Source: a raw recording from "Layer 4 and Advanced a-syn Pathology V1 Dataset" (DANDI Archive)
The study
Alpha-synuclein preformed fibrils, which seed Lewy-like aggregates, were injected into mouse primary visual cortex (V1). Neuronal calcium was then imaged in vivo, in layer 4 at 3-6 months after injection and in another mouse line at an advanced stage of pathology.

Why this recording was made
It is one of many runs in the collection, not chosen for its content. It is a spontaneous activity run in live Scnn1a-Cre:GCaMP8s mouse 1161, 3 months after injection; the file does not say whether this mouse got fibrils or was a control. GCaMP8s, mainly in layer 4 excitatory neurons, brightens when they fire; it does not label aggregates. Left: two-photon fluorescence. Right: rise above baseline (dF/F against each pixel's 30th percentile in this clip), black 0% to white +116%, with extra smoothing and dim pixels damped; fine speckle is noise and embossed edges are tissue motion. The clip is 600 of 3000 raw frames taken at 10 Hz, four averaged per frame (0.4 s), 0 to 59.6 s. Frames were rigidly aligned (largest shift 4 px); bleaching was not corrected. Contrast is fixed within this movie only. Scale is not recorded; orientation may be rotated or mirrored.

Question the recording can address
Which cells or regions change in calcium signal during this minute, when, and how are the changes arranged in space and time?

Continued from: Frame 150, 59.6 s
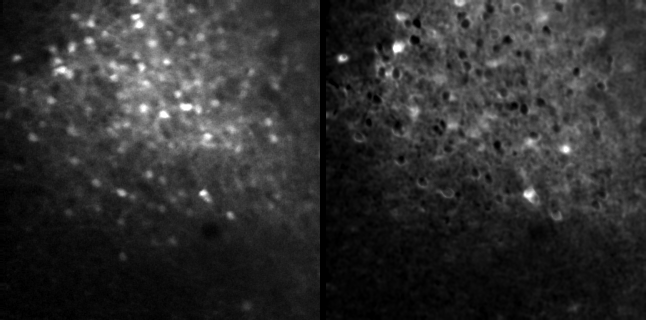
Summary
Layer 4 excitatory neurons receive thalamic visual input and excite one another. When they spike, calcium enters, GCaMP8s brightens, and the signal fades as calcium is cleared. Over this minute the network alternates between near silence and shared rises, in which the neuropil lifts broadly, by roughly 15-35%, while a changing minority of somata brighten strongly. Stronger rises occur at about 0.4-3 s, 7-12 s, 14-18 s, 22-26 s, 27-31 s, 37-38.5 s, 45-52 s with a pause at 48.0 s, and 55 s to the end with dips at 56.4 s and near 57.6 s. Deep silences fall near 13.6, 35.6 and 52.8-54.4 s; the longest lull is about 39-45 s. Within each event, activity passes between neurons, many probably bursting, and some outlast the neuropil. Thalamic, recurrent or arousal-related drive could produce this. Somata that look dark during events mostly stay at or above their own baseline, so they are probably neurons left out rather than cells moved out of focus. Motion does blur parts of several events, but others (22-29.6 s, 55.2-56.8 s) rise and fall in sharp, steady tissue.

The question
The movie answers this largely. Neuropil calcium changes together across the densely labelled region, often within 0.4 s and without a consistent starting point or travelling front, while active somata are scattered and staggered. The contrast between 0.0 or 32.0 s and 14.8, 48.8 or 59.6 s shows the network state changing. Different neurons dominate: one beside the bright pair at 10.8-11.6 s, one upper-left soma at 16.8 s and another at 48.8 s, the elongated lower-edge neuron at 46.8 and 48.8 s, and the soma above the vessel at 37.6 and 59.6 s. Blur at moments such as 2.4, 17.6, 37.6 and 59.6 s makes small signals and some cells' timing uncertain there. With treatment unknown, nothing here shows a synuclein effect.

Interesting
1. Shared activity often restarts after a pause of under a second (26.4, 48.0, 56.4 s). This could mean a longer active state made of pulses of thalamic or recurrent drive. I am moderately sure of the pattern, unsure of its cause. Silencing thalamic axons during faster, motion-corrected imaging would test it.

2. Tissue motion accompanies parts of many large rises, suggesting movement or arousal may sometimes drive the network. Yet motion at 42.4 s brings little rise, and the jump at 55.2 s comes without visible movement, so displacement is neither sufficient nor necessary. Confidence in an arousal link is low. Test it with pupil and running records plus a calcium-insensitive fluorophore.

3. Some neurons stay active as the population quiets: one upper-left soma strengthens at 47.6 s and stays intense through the 48.0 s pause. It could receive different input, have higher excitability, or clear calcium slowly. I am fairly sure the signal persists, less sure it reflects continued spiking. Targeted electrical recording of that cell during imaging would separate these, and repeated sessions would show whether the trait is stable.

